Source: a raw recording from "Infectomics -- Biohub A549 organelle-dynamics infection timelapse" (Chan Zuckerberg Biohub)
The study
The archive films live A549 human lung adenocarcinoma cells carrying fluorescent organelle reporters, in 3D over time on a label-free and light-sheet microscope (Mantis), either uninfected or infected with Zika or dengue virus (MOI 5 here).

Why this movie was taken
It is one uninfected control field (well B1; no virus or vehicle added) among 12 control, 6 Zika and 12 dengue fields with this marker, for comparison with infected wells. It was not chosen for any event and may be uneventful. Top: light-sheet fluorescence, green = G3BP1, a cytosolic protein that gathers in stress granules. Magenta is assigned to a viral sensor, but this well shows only background there, so its cells appear to lack it. Bottom: label-free phase of the same field, one plane. 44 frames, 27.6 min apart, from 4 to 23.8 h after the plate's other wells were infected; 0.183 µm per pixel. Fluorescence is a projection that may not span the full cell depth, shown at gamma 0.7 with fixed contrast; bright parts can saturate. Bleaching, drift and focus are uncorrected. Fields of one well may overlap.

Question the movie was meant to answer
Without virus, how are G3BP1 distribution and brightness, cell shape and cell number at the start, and do they change over about 20 h?

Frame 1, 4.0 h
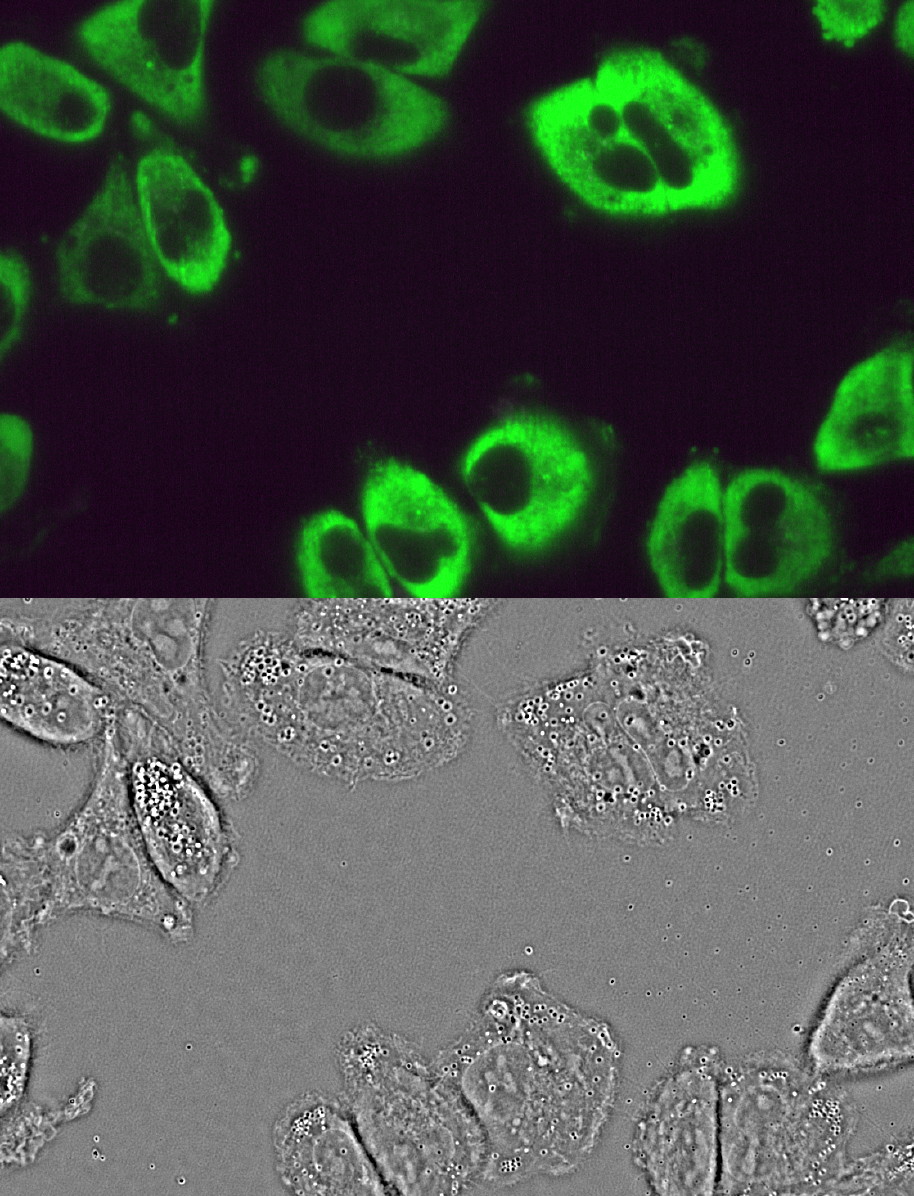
These are A549 lung adenocarcinoma cells, an epithelial line that spreads on the substrate and divides into loose colonies. Their reporter, G3BP1, is an RNA-binding protein. From other work, when stress stalls translation initiation and polysomes release their mRNA, G3BP1 condenses with that RNA into stress granules; flaviviruses can interfere with this response. This uninfected well tests whether G3BP1 stays dispersed over about 20 h of ordinary growth and imaging.

At the start, the cells look largely unstressed. G3BP1 fills the cytoplasm and is excluded from the nuclei, which appear as dark ovals where phase shows nuclei with nucleoli. Some cytoplasm is finely grained, but no cell holds the large, discrete foci expected of stress granules, although saturation could hide small ones in the brightest pair. Reporter level differs several-fold between neighbours, probably from unequal expression, with cell thickness contributing.

About 18 cells, many cut by the frame edge, sit in pairs and small groups with open substrate between them, so there is room to spread and divide. Several have lobed or apparently double nuclei, not unusual in this aneuploid line. Refractile droplets, probably lipid or lamellar bodies, crowd some cells. One knobbly, rounded cell at the upper edge may be dying, but a single frame cannot settle that.

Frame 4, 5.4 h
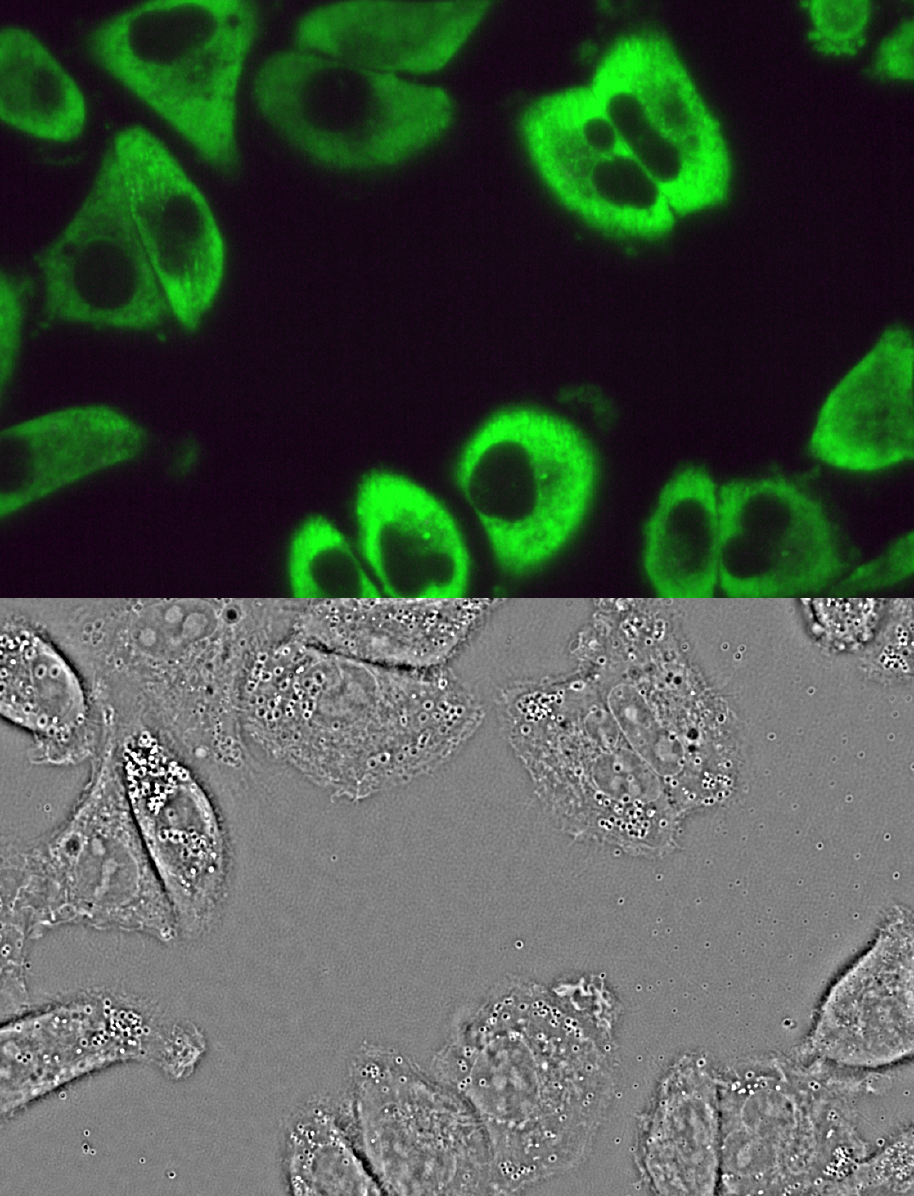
The cells are crawling and reshaping, with no sign of a stress response. The clearest mover, at the left edge, pushes a ruffled front into open substrate. Its body follows steadily, from a rounded end to a long, polarised cell with droplets packed behind the tip. Actin assembly at the front, new adhesions and contraction behind probably drive this, although actin is unlabelled. G3BP1 is faint in the ruffle and stronger in the body, as expected where a thin protrusion holds little cytoplasm.

The triangular cell in the upper left ruffles, fills that side with a G3BP1-containing wedge by 4.9 h, and is already drawing it back at 5.4 h, so this advance does not last. A ruffle on its other margin at 4.9 h is followed at 5.4 h by a round, G3BP1-free vacuole just inside, perhaps fluid caught by the ruffle. The large cell in the lower group shifts its ruffles around its rim and barely travels, so its protrusion is not yet polarised.

G3BP1 stays diffuse and outside nuclei. One or two small bright specks beside nuclei are too few to indicate stress granule assembly. No cell divides, and the rounded cell at the upper edge keeps its knobbly rim without breaking up, leaving its fate open.

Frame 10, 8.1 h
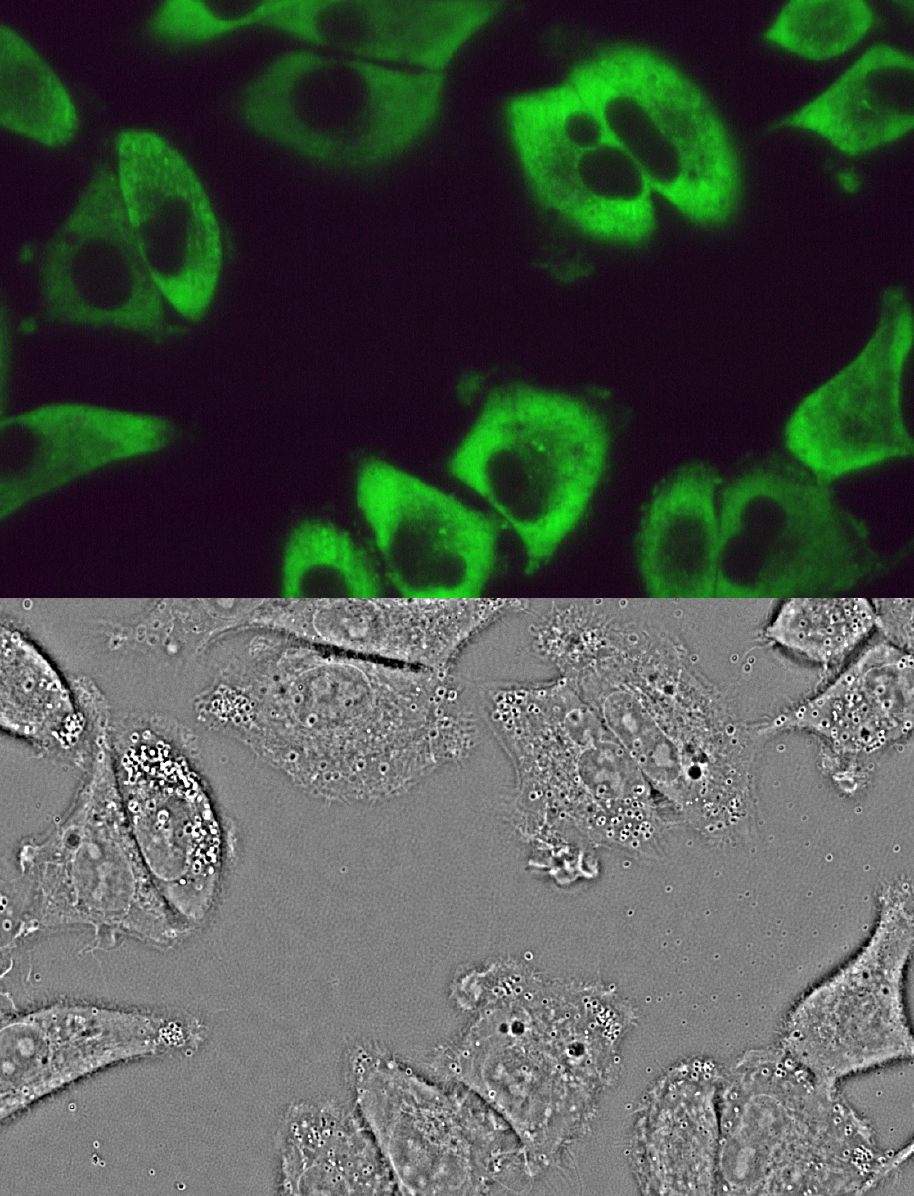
The cells remain migratory and unstressed, and ruffling appears to feed fluid uptake. In the large lower cell, ruffles keep switching sides while round vacuoles, dark in phase and empty of G3BP1, appear in the cytoplasm. The first is already about 2.9 µm wide when it appears at 5.8 h, then shrinks steadily to about 1.9 µm by 8.1 h, and others join it. The bright pair, which already held small ones, gains a larger one at 7.7 h. These are probably macropinosomes, made when ruffles fold over and seal in medium, a process known to be enhanced by mutant KRAS, which A549 carries (PMC10720203). Arriving large and then shrinking fits a maturing macropinosome losing fluid (as in macrophages, PMC9630563) better than a swelling endosome, although closure itself is not resolved.

The rounded cell at the upper edge flattens into an angular, smooth-edged cell late in the interval, so death now looks unlikely. Its neighbour crawls into view, elongates, then ruffles in a new direction, while the triangular upper-left cell crawls partly out of the field. The cell at the right edge stretches a narrow process away from the lower group.

G3BP1 remains diffuse, with only a few specks beside nuclei. Cells dim by roughly a fifth from the start, but cells in other wells dim alike over the same hours, so bleaching or illumination is likelier than protein loss. No division is visible.

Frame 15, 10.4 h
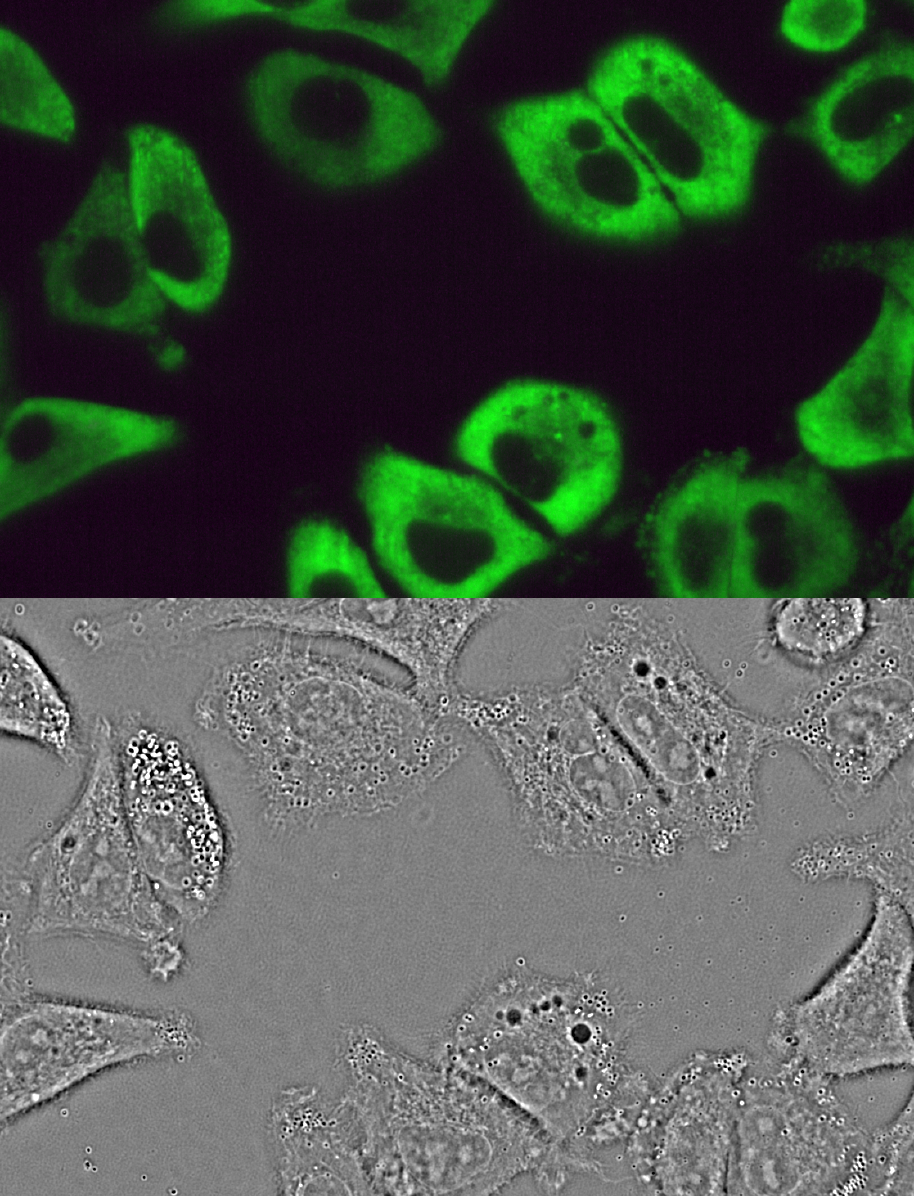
Ruffling followed by vacuole formation strengthens the macropinocytosis reading. The left cell of the bright pair carries a ruffle beneath its free edge at 8.1 h; half an hour later it is gone, and small G3BP1-free vacuoles lie just inside that edge, then become hard to find. In the large lower cell, vacuoles increase from about two to five or more. The largest, about 3.3 µm wide, appears between 10.0 and 10.4 h beside a smaller one, where no vacuole was visible before. That abrupt arrival suggests new uptake more than gradual swelling, although fusion within half an hour is possible. The cell's ruffles have subsided and its edge has smoothed by then.

Cell contacts are also being remodelled. A G3BP1-free cleft opens between the bright pair, and another widens between the upper cells, probably as junctions yield to contractile tension, while slender processes still link neighbouring groups.

The cell at the upper edge contracts back into a disc with only a hazy, G3BP1-poor centre. Mitotic rounding or weakened adhesion could explain this, so its earlier flattening did not settle its fate.

G3BP1 elsewhere remains diffuse, with isolated specks beside the lower cell's nucleus and no stress granules. No division is visible.

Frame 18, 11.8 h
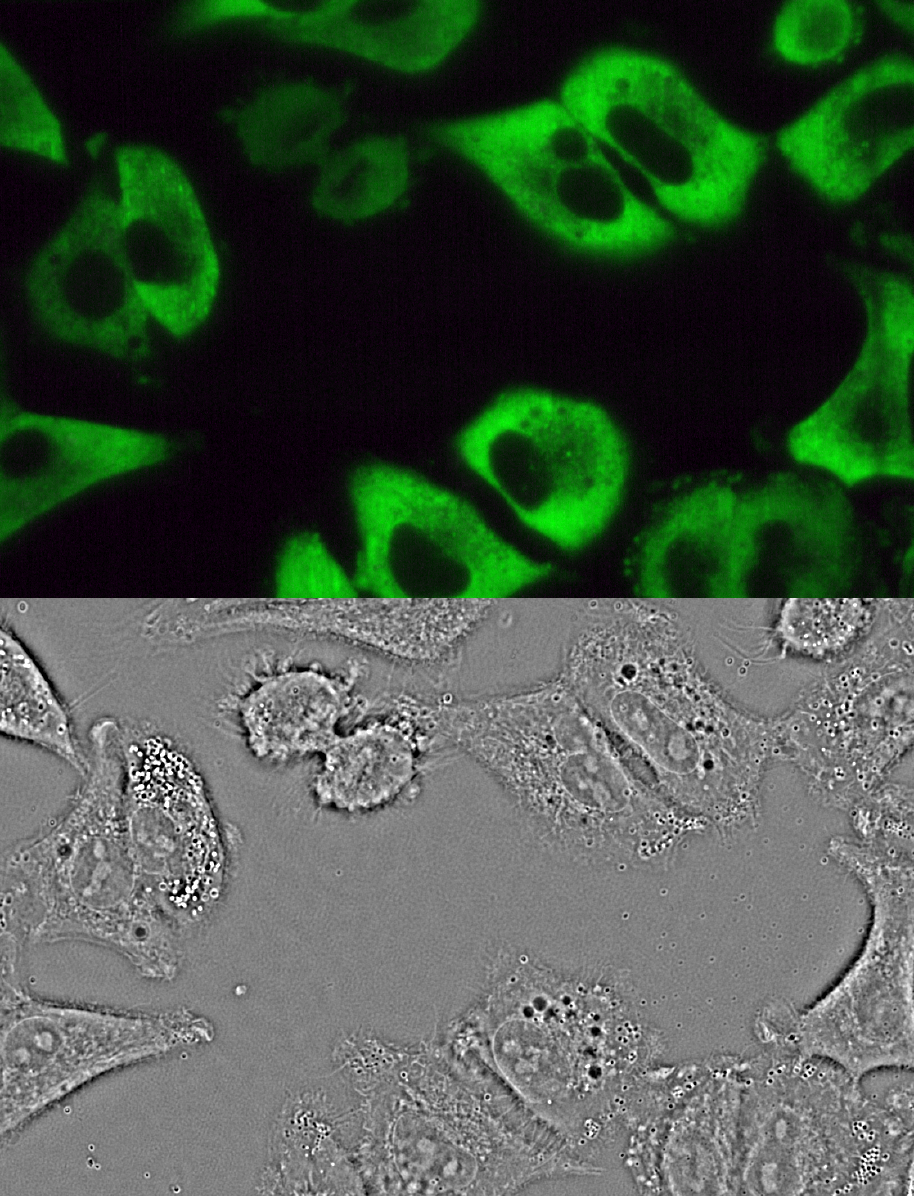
The population is still cycling: the previously spread cell between the left pair and the bright pair completes the movie's first visible division. It is flat with a G3BP1-free nucleus at 10.9 h; by 11.4 h it is a smooth oval held by radiating retraction fibres, and G3BP1 has entered the nuclear area, leaving only a faintly dimmer centre, as expected after nuclear envelope breakdown. By 11.8 h two daughters with blebbed, ruffled edges lie side by side, so furrowing took under half an hour, presumably driven by an actomyosin ring. Final abscission is unresolved. Their dimness may partly reflect height outside the sampled depth.

The round cell at the upper edge stays single throughout, making ordinary mitosis less likely there.

In the large lower cell, a ruffle returns at the free edge and a vacuole lies near its base before the ruffle disappears, again consistent with macropinocytosis. Its largest older vacuole shrinks from about 3.3 to roughly 2 µm within an hour, as macropinosomes do when they lose fluid. The bright pair's cleft widens, spanned by fine strands that probably mark remaining adhesions. No stress granules assemble, even through division.

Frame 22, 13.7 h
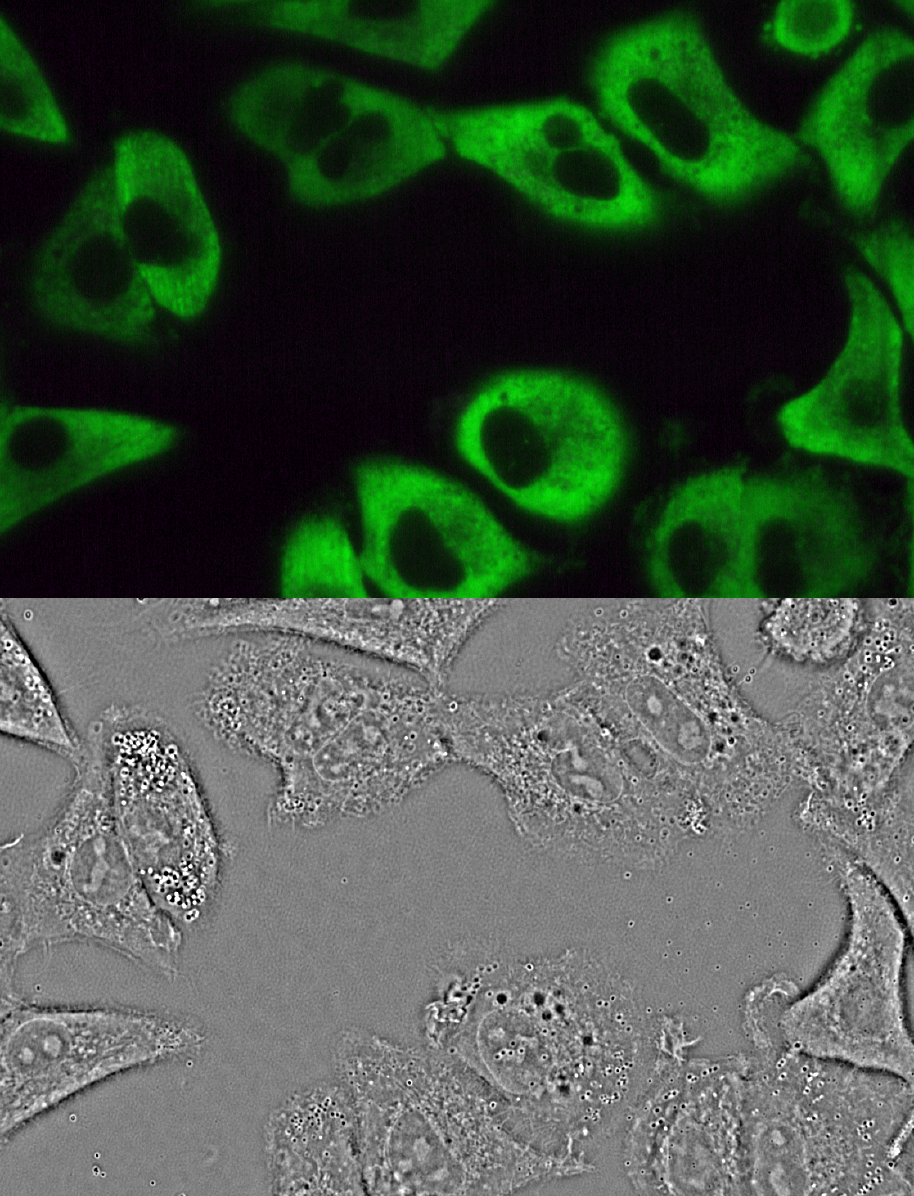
The daughters leave mitosis and return to interphase. By 12.3 h they have lost most of their blebs, and G3BP1-free nuclei are visible again, consistent with rebuilt nuclear envelopes. Over the next 90 minutes they flatten and spread, presumably by re-forming adhesions; by 13.7 h they press together and meet the neighbouring bright cell. The slit between them at 13.2 h is no longer clear, probably through renewed contact or overlap, although late furrow regression cannot be excluded. Their G3BP1 brightens as they settle, supporting the idea that their earlier dimness partly reflected height.

In the large lower cell, a ruffle appears at one free edge, a larger one grows at another, then that one compacts, while dark vacuoles persist. At the right edge, a ruffling neighbour advances alongside the tapered cell.

The bright pair's cleft narrows, then reopens, so the contact fluctuates rather than steadily failing. The upper round cell remains single, further weakening ordinary mitosis as its explanation. G3BP1 stays diffuse, without stress granules.

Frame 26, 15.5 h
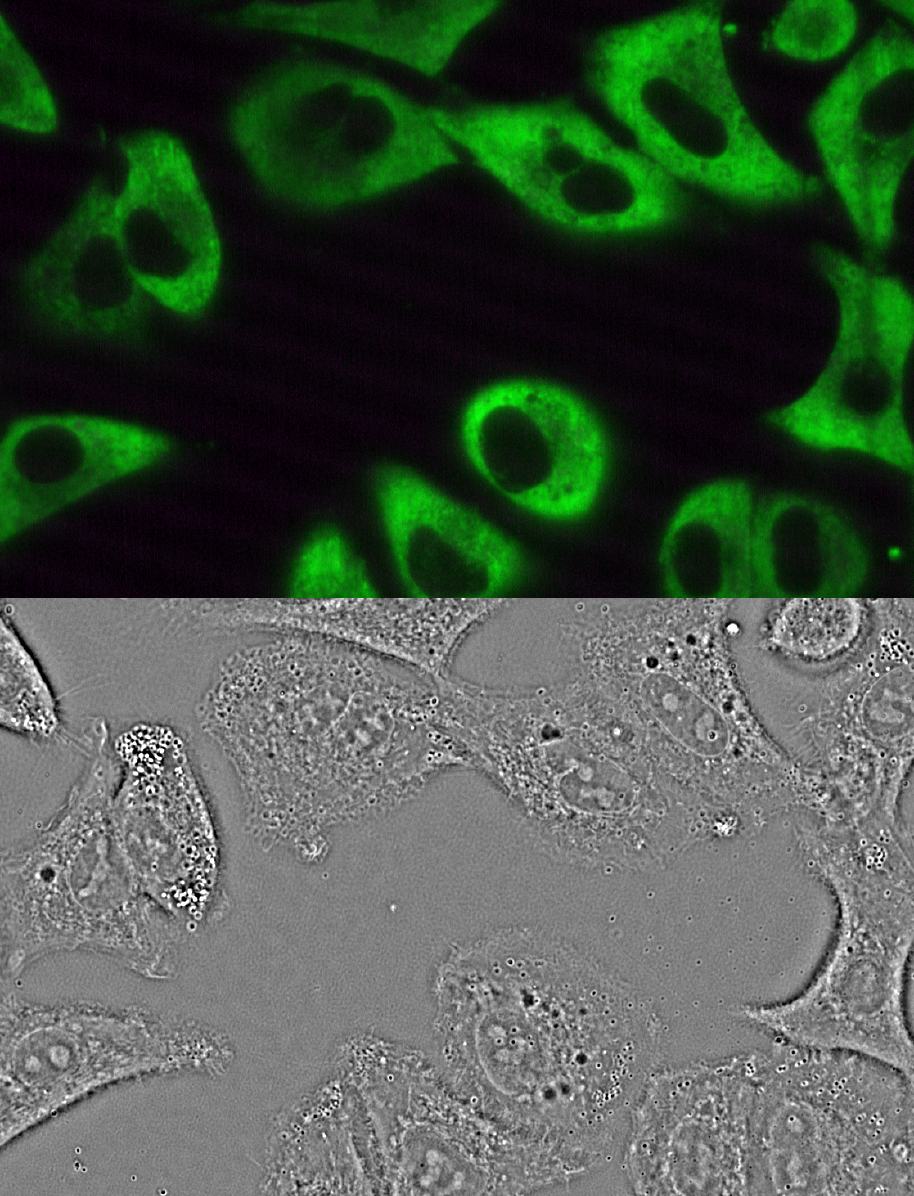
The recently divided cell now looks more like one binucleate cell than two separate daughters. Its nuclei press together within a shared oval of G3BP1, and no boundary between them is clear from 14.1 h onward. Furrow regression before abscission would explain this, but daughters overlapping in height remain possible.

Elsewhere protrusions stay transient. The cell in the upper-left corner spreads toward the droplet-rich pair by 14.6 h, then withdraws to a blunt end trailing fine fibres by 15.5 h. Contact inhibition is a plausible cause. The tapered cell at the right edge loses its ruffle by 14.1 h and keeps a pointed process beside a concave edge, probably under actomyosin tension between adhesions.

The large lower cell ruffles briefly at its upper margin, then its side ruffles subside, while vacuoles persist. Its G3BP1 outline contracts at 15.5 h although phase shows it still spread; neighbours shrink similarly, suggesting a changed sampled depth. G3BP1 shows only isolated specks, with no stress granules.

